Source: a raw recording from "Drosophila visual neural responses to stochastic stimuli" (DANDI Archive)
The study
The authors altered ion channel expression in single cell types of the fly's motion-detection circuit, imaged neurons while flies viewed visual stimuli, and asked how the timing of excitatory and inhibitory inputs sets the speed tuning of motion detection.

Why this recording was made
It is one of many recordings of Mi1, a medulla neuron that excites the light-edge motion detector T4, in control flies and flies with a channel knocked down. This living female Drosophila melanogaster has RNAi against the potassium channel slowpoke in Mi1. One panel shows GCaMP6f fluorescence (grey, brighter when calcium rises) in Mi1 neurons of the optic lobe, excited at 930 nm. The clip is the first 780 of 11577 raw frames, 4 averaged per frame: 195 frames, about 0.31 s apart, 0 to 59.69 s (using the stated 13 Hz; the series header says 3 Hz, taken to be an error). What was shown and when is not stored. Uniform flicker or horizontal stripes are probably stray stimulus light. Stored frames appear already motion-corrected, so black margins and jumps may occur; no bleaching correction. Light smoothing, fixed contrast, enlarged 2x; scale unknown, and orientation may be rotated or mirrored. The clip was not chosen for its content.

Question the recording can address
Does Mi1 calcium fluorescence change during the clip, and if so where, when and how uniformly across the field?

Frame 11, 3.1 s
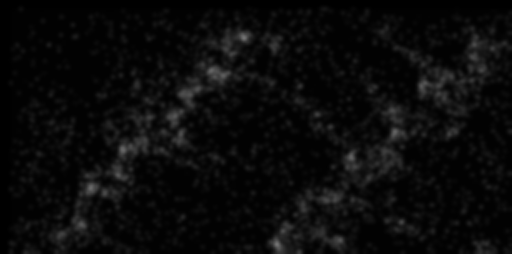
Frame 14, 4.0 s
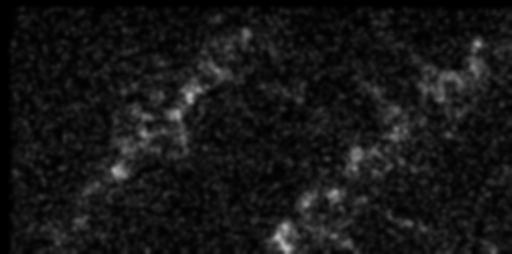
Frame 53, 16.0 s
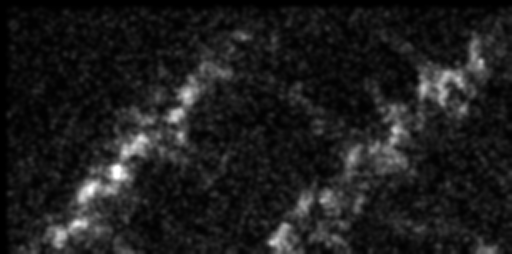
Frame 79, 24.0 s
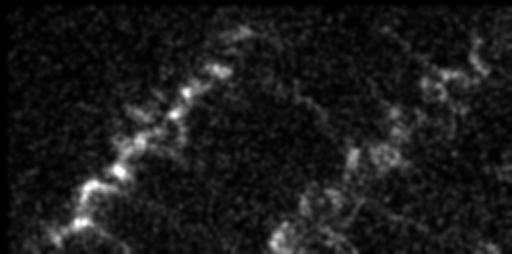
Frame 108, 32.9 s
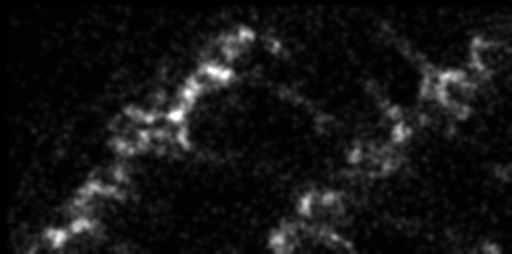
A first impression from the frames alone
Mi1 calcium climbs in darkness about 1 s after light-off, before the next pulse. Upper branched arbors are already strongly bright at 6.8 s while the background is dark, and again at 15.1 and 27.1 s. The lowest puncta are clear in darkness at 11.7, 15.1 and 23.7 s. According to the notes, the climb starts about 1 s after each pulse ends, recurs after the last pulse, and is absent before the first. Mi1 is regarded as an ON cell whose calcium falls or stays low after light-off, so a large delayed rise in darkness is unexpected. It could be rebound, altered repolarization after slowpoke knockdown, network feedback, or a display event that does not leak into the detector. The events are seen; the causes are inference.

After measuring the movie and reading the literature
Mi1 calcium climbs during darkness between flashes
In one fly with a potassium channel knocked down in its Mi1 vision neurons, calcium rose in the dark gap after each of seven light pulses, starting roughly 0.7-1 s after light-off; whether the cells rebounded or the screen showed something the detector missed cannot be decided from this recording.

What could not be tested comes first: there is no stimulus log, and none of the five other movies contains light pulses. So neither the cause of this rise nor any role for slowpoke can be settled here.

What is seen: Mi1 is an ON cell, expected to brighten at light-on and fall quiet at light-off. In this one fly, seven stray-light pulses recur every 4.0 s, and after 7 of 7 calcium falls to a trough and then climbs through the dark gap, at 27 of 31 sites in every gap. It passes the pre-pulse maximum in 7/7 gaps in six of seven regions. Averaging four raw frames blurs timing to about 0.3 s but cannot make a climb across four or five dark frames.

The rise has some spatial order. Upper-right arbors lead the right-band centre in 7/7 gaps; other steps of the order hold in only 5/7. The dark map does not resemble the ON map (r = -0.08), and upper-right arbors jump little at light-on while the centre jumps strongly.

Rebound or unseen picture? For biology: background behaves like scattered cell light. Half-rise time gets later with each cycle in all seven regions by sign, but significantly in only three, while pulse phase hardly moves. Every other movie carries row banding that may be display refresh; none is detected here, with a limit near 0.4 raw units. But it is missing during the pulses too, so it may only mean different shielding or a static image.

Against biology: at time 0 all columns show a strong transient without added background, so Mi1 can be driven by something the detector misses, or by scan onset. From 1.2 to 3.7 s the field is equally dark and nearly flat, although the upper right creeps up just before the first pulse. After the last pulse activity remains high to the end, as a dim stimulus might cause. I give a biological rise about 45%, an unseen display event about 42%.

The nearest paper opened, PMC13211874, reports Mi1 calcium returning to baseline at light-off; a delayed rise above baseline would be what is left as new. The source paper could not be opened, so its Methods may name the stimulus. The decisive checks are this recording's stimulus log and the opening minute of control recordings.

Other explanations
1. Screen event not leaking into the detector, e.g. dim, grey or patterned stimulus in the later part of each gap (about 42%). For: ordered onset, map unlike ON, unleaked transient at time 0, sustained activity after 32 s with short autocorrelation like the two other slowpoke movies (0.69 vs 0.61-0.63). Against: no added light or banding, latency drift (significant in 3/7 regions), gradual climb; early at both ends of the field, though the left side holds in only 5/7 gaps. Test needed: stimulus log; cannot be run. 
2. Slowpoke loss as the cause (at most 10%, within the biological reading). Untested: no control with these pulses. 
3. Response to the scanning laser unmasked by dark adaptation, or locomotion/arousal (about 8%). Not measured; the near-flat pre-pulse period speaks against the first, seven regular repeats against the second. 
4. Drift, focus, saturation, display scaling or averaging (under 3%): checks. 
5. Anticipation of the next pulse (about 2%): present after the very first pulse, where it is largest at the upper right (97).

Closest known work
Nearest: PMC13211874 (opened, passages). Same: Mi1, GCaMP6f, full-field flashes (5 s each), transient ON response. Differs: calcium returns to baseline at light-off, no later dark rise is stated; also reports a slow OFF subfield of the Mi1 filter and C2 inhibition of Mi1. What is left as new, if real: a rise above baseline 0.7-1.2 s into darkness, earliest in one weakly ON-driven group. 
PMC8891015 (opened, passages): Mi1 voltage is positively correlated with luminance; Mi9 is the cell active in darkness. 
PMC8371135 (opened, passages): centre-surround and disinhibition in OFF-pathway cells. 
PMC7485980 (opened, passages): L2 calcium rises in the dark; a different cell. 
PMC7655108 (opened, passages): channel and receptor localisation, no such response. 
PMC4537103, PMC6584069 (abstracts only): rebound in mammals.

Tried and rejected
Uniform light leak: not supported, though background rises slightly with cell signal and its intercept is a little higher in the gaps (4.02) and late (4.37) than before the pulses (3.83). Motion and saturation: small. One-way moving edge: poor fit to mean latencies, but left-side order holds only 5/7. Strict inverse relation of ON and dark amplitude: not supported (-0.08). Drift caused by shrinking amplitude: amplitude and latency not significantly related (p at least 0.18), but n=7. Autocorrelation as a dark/stimulus test: ambiguous. Banding: the first test was weak, repeated with neighbours, bootstrap and injections. 
Processing: averaging 4 raw frames blurs time to 0.31 s and mixes light and dark in the edge frames, so 0.3 s latency steps are one frame; it cannot create a climb over 4-5 all-dark frames. Smoothing and gamma 0.9 cannot either. Stored motion correction is unlikely. If the 3 Hz header were right, all times would be about 4.3 times longer. The excerpt starts at raw frame 1, so what preceded time 0 is unknown.

